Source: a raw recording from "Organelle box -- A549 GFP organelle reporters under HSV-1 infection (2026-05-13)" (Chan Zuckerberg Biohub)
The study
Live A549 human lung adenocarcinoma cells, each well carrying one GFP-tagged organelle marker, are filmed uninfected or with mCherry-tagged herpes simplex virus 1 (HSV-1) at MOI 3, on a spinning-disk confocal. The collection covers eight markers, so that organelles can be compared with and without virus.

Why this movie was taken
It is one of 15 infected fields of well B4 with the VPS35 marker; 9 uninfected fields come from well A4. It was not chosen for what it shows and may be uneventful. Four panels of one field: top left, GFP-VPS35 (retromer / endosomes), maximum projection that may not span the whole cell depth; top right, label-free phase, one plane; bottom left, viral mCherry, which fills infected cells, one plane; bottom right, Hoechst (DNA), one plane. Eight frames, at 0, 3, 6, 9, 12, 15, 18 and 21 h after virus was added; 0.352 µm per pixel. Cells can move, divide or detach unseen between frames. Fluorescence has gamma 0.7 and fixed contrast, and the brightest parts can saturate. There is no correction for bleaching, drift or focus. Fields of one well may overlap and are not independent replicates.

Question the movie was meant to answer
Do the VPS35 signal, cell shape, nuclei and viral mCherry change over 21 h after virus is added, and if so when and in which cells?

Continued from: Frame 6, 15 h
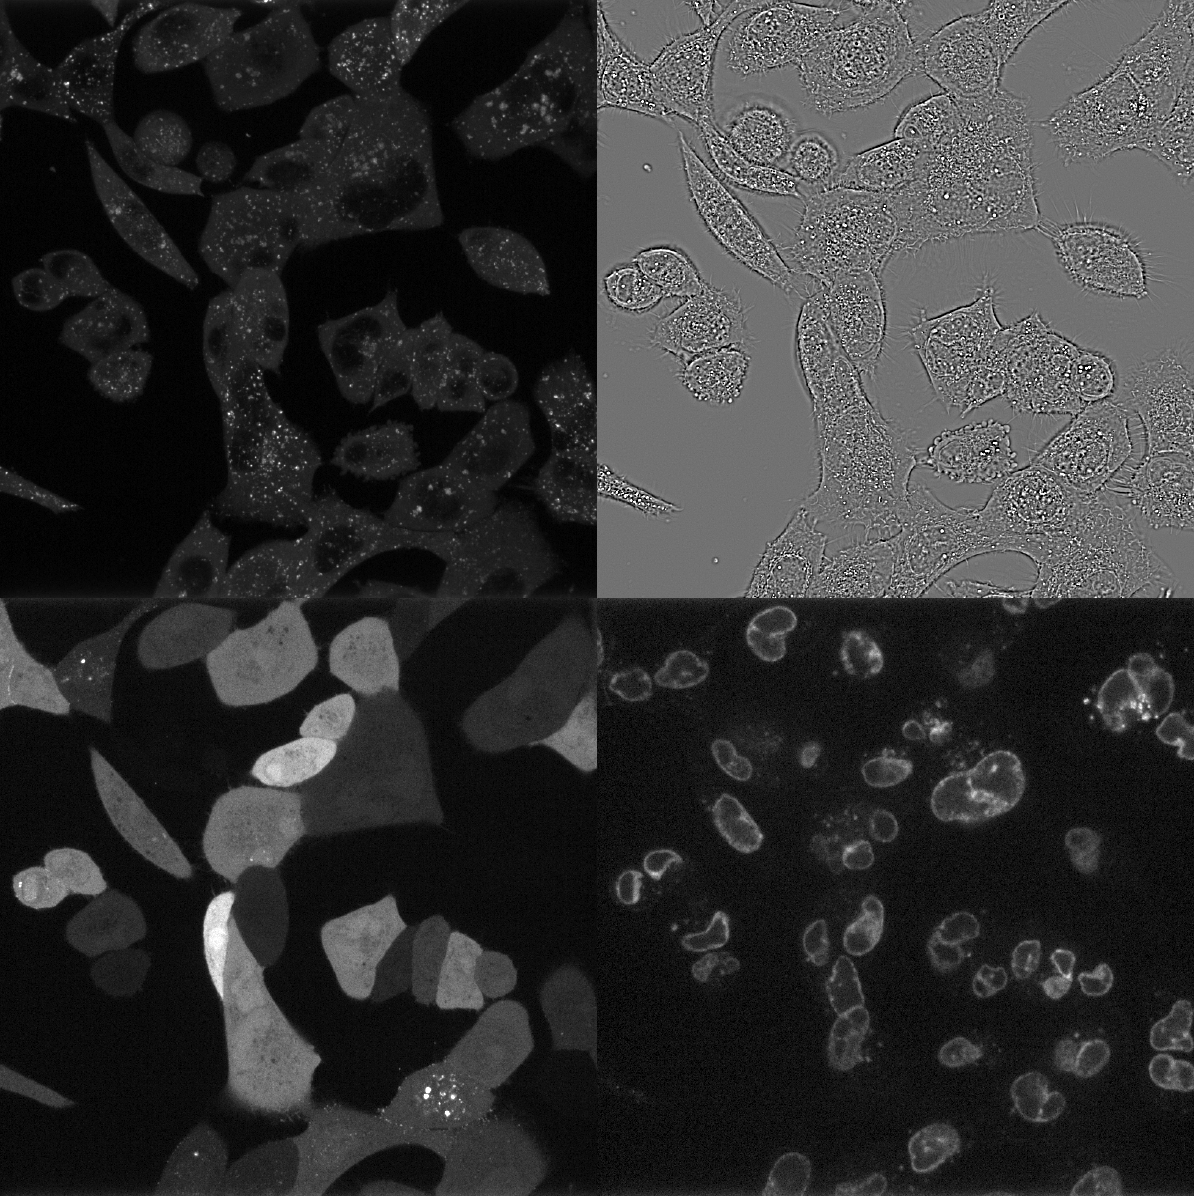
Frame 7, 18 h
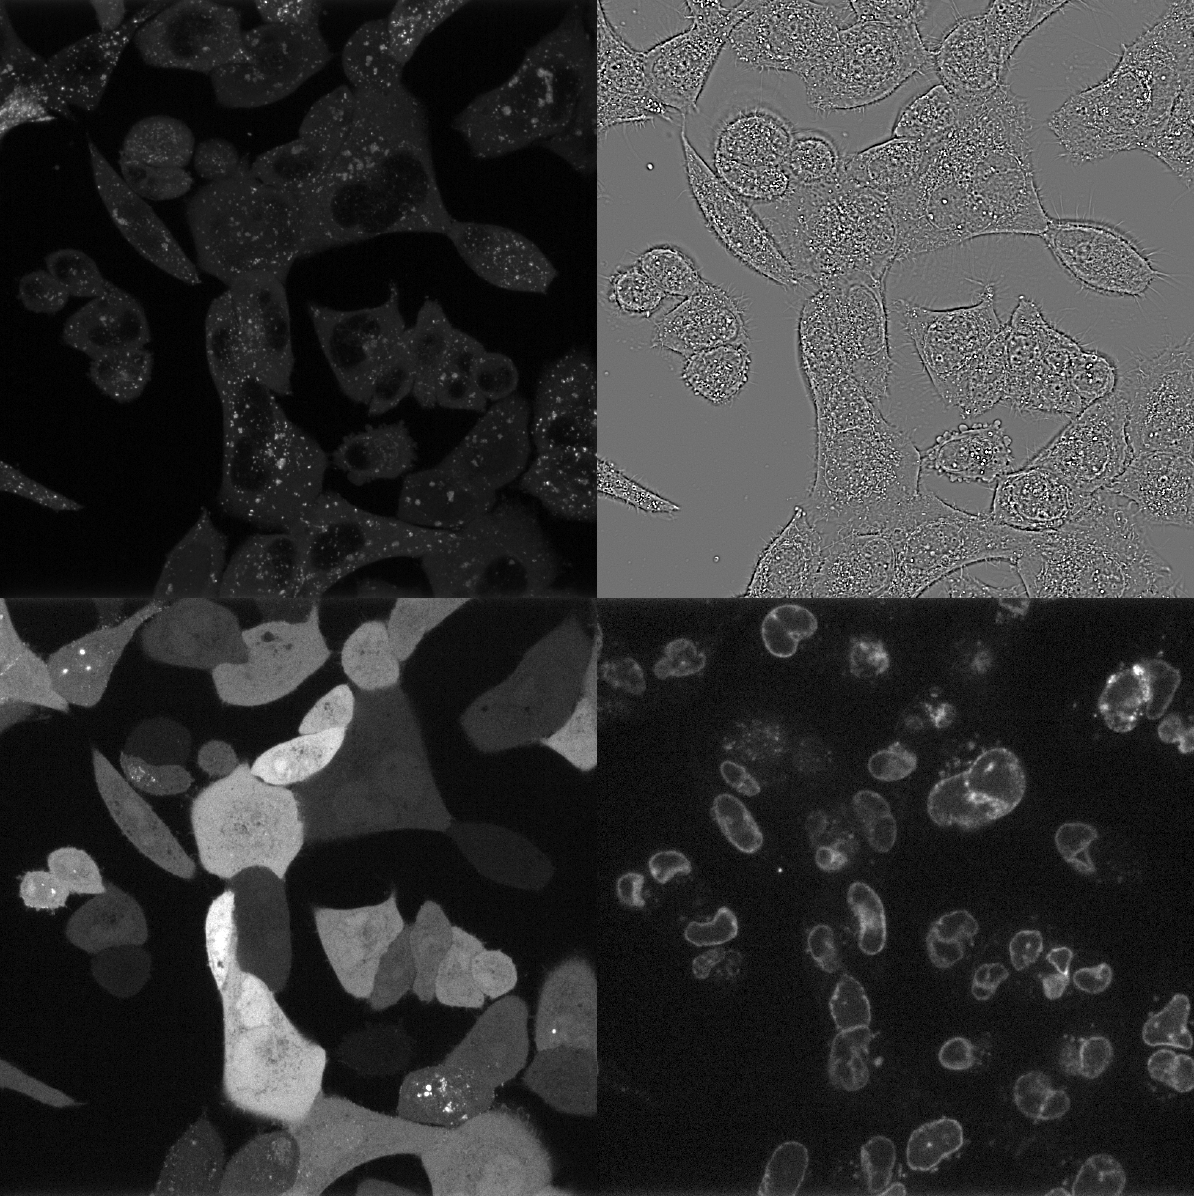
Viral gene expression has now reached the last holdouts. The lens-shaped former largest flat cell, the blebbing cell and the large upper rounded cell all show faint mCherry, and the small rounded cell beside it is clearly positive. The lens cell's nucleus has also become hollow and chromatin-rimmed. Their contraction or blebbing therefore preceded detectable reporter, making the infection-independent explanation I offered at 12 h less likely, though stress could have contributed.

Elsewhere viral protein keeps accumulating, notably in the central and lower-margin cells. In the broad lower cell, mCherry now stands out in two nuclear-shaped compartments, supporting two nuclei in one cytoplasm. The large bilobed-nucleus cell stays dim despite its early hollowing, perhaps diluted by its volume. The focus-bearing lower cell and an elongated upper cell, now also with foci, have rounded up while neighbours stay spread.

GFP-VPS35 puncta fade in the bright central cell but enlarge or cluster in the broad lower and an upper-right cell, suggesting cell-specific endosome remodelling.

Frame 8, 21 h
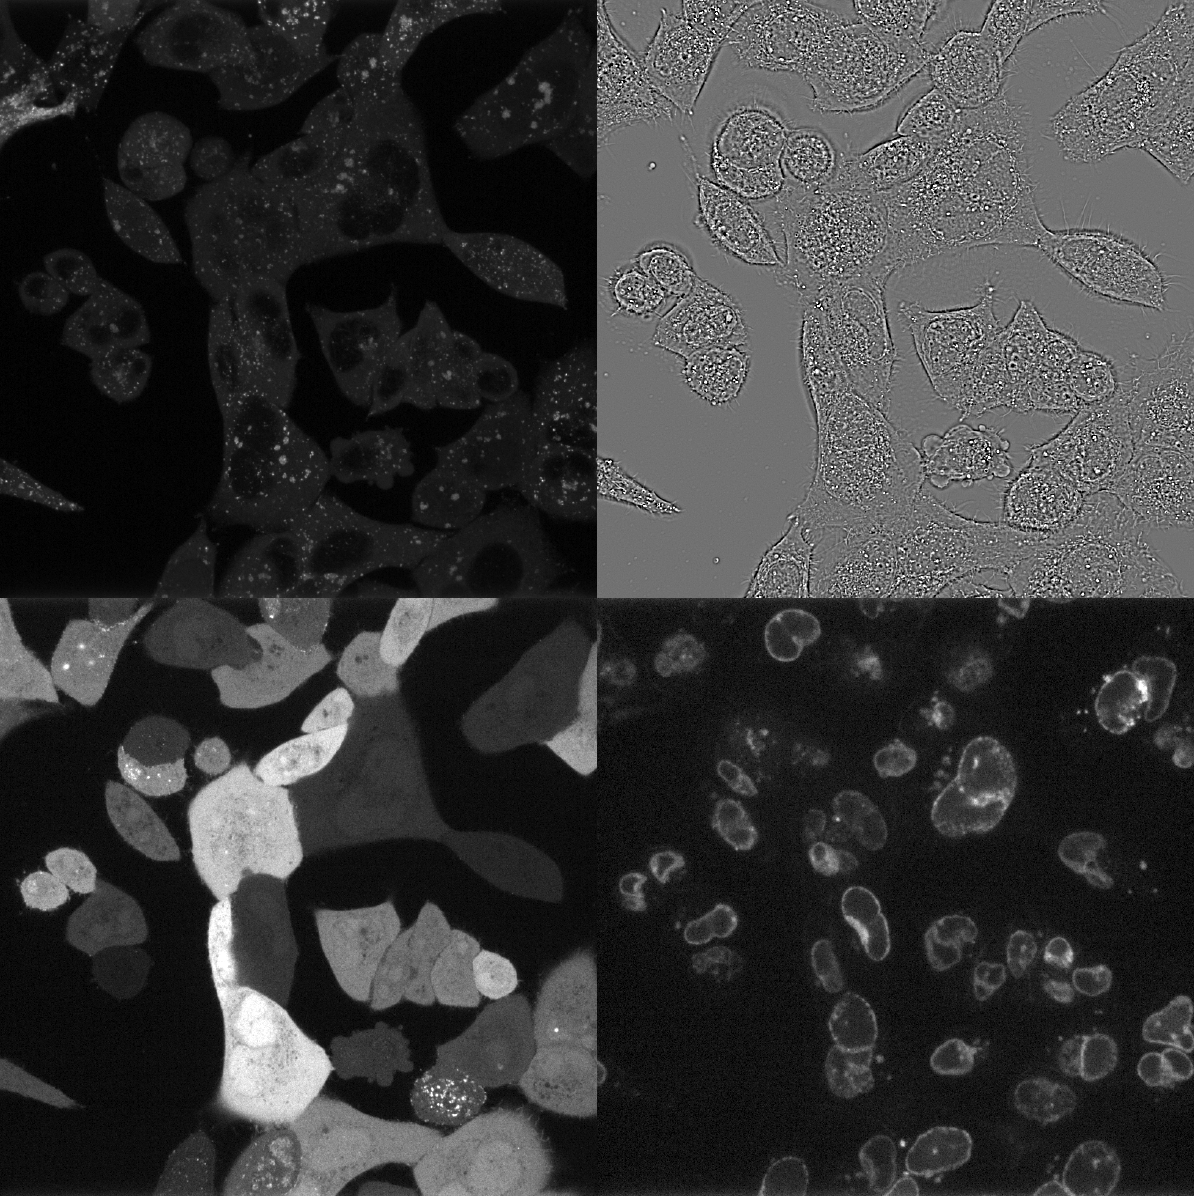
Infection has moved from recruiting new cells to accumulating viral protein in cells already expressing it. The blebbing cell, barely positive at 18 h, now clearly contains mCherry, confirming it as infected; because it retains the protein, its membrane is probably still intact. The crescent-shaped cell in the upper rounded pair brightens more than twofold, and its existing foci brighten with it. The bilobed-nucleus cell scarcely changes, so its low level is a plateau and not just a late start. In the rounded lower cell, the few large foci give way to many smaller ones that are now spread through the cytoplasm as well as the nuclear area. Dispersal of nuclear assemblies, new cytoplasmic foci or rounding of the cell through the focal plane could each explain this.

The nuclei of the broad lower cell and a lower-margin cell stay slightly richer in mCherry than their cytoplasm, without a clear further rise. Two unequal neighbours in the central-right cluster now match in brightness, through fusion or simply catching up. The upper spindle cell shortens, leaving a thin retraction fibre, while most of the sheet stays attached.

Small GFP-VPS35 puncta look fewer or dimmer in several cells, though bleaching or focus could contribute. Large spots persist in the bilobed-nucleus, broad lower and upper-right cells. Retromer remodelling therefore remains cell-specific.

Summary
HSV-1 takes over the nucleus to express and replicate its genome, then uses cytoplasmic membranes for assembly. Retromer, reported by GFP-VPS35, returns cargo from endosomes.

At 0 and 3 h the A549 cells formed a mostly flat sheet with scattered VPS35 puncta, mitotic or abnormal nuclei and no detectable mCherry. By 6 h many cells had contracted and gaps had opened, while only a few showed faint mCherry. By 9 h mCherry was bright in four cells, and many nuclei had Hoechst-poor interiors with chromatin rims, consistent with viral replication compartments pushing chromatin outward. Expression spread from about 27% of the cell area at 9 h to 73% at 12 h, 92% at 15 h and all of it by 18 h, then kept accumulating to 21 h. Some neighbours probably fused: separate outlines in the central and lower sheet became evenly filled cells with two or more nuclei by 15 h.

Contraction was not one-way. From 15 h, part of the sheet spread and renewed contacts, while other cells stayed rounded or blebbing. VPS35 puncta changed cell by cell, becoming sparse in some and coarser in others. The reporter's onset was therefore staggered, although virus was added once. Onset differing by more than 3 h between cells is known for HSV-1 (PMC5671993); here it spans about 12 h, and later cells could include secondary infection.

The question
Largely answered. mCherry clearly changes: absent at 0–3 h, faint in a few cells at 6 h, bright in four at 9 h, and in all followed cells by 18 h. Nuclei clearly hollow from 9 h, including cells with faint or undetectable reporter. Shape changes from 6 h, often before reporter: cells cover 81% of the field at 3 h and 55% at 12–15 h, recovering only to 58% at 21 h. Two uninfected fields show none of this. They stay mCherry-negative, largely keep filled nuclei and close their gaps, while a second infected field repeats the sequence.

VPS35 changes too, less uniformly. Allowing for the dimming background, puncta density falls about 40% by 21 h in this field and the second infected one, but under 5% in the uninfected fields, so bleaching alone does not explain it. Diffuse GFP falls by nearly half, against 22–31% without virus. Contracted, thicker cells blur puncta and may account for part of the loss. Larger spots appear from 12 h in the oval and focus-bearing cells, from 15 h in the bilobed-nucleus and upper-right cells, and by 18 h in the broad lower cell. Which cells lose and which coarsen does not follow mCherry level simply.

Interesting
1. Contracted cells spread again while expressing viral protein: the central cell is oval at 12 h, about 620 µm², and flat at 15 h, about 870 µm², with new contacts. Early contraction may be a reversible cytoskeletal response, or fusion may help the cell spread. The change is clear, its cause is not. Film actin, focal adhesions and a membrane marker alongside mock-treated and UV-inactivated-virus controls.

2. Nuclear remodelling and mCherry level are poorly coupled. The large bilobed-nucleus cell is hollow by 12 h, yet its reporter levels off between 18 and 21 h at about a fifth of the central cell's. It may dilute the reporter in a large volume, or have restricted late expression. I am fairly confident of the mismatch. Stain ICP8 and late proteins, and measure volume-corrected mCherry and viral genomes.

3. mCherry foci start inside the hollow nucleus of one lower cell at 9 h, multiply, and reach the cytoplasm by 21 h, while VPS35 spots in the same cell coarsen. The two signals overlap no more than chance, although GFP is a projection and mCherry one plane, so the foci are probably not retromer endosomes. Viral protein assemblies or aggregates are possible. Test with capsid, ICP8, LAMP1 and EEA1 staining, plus correlative electron microscopy.

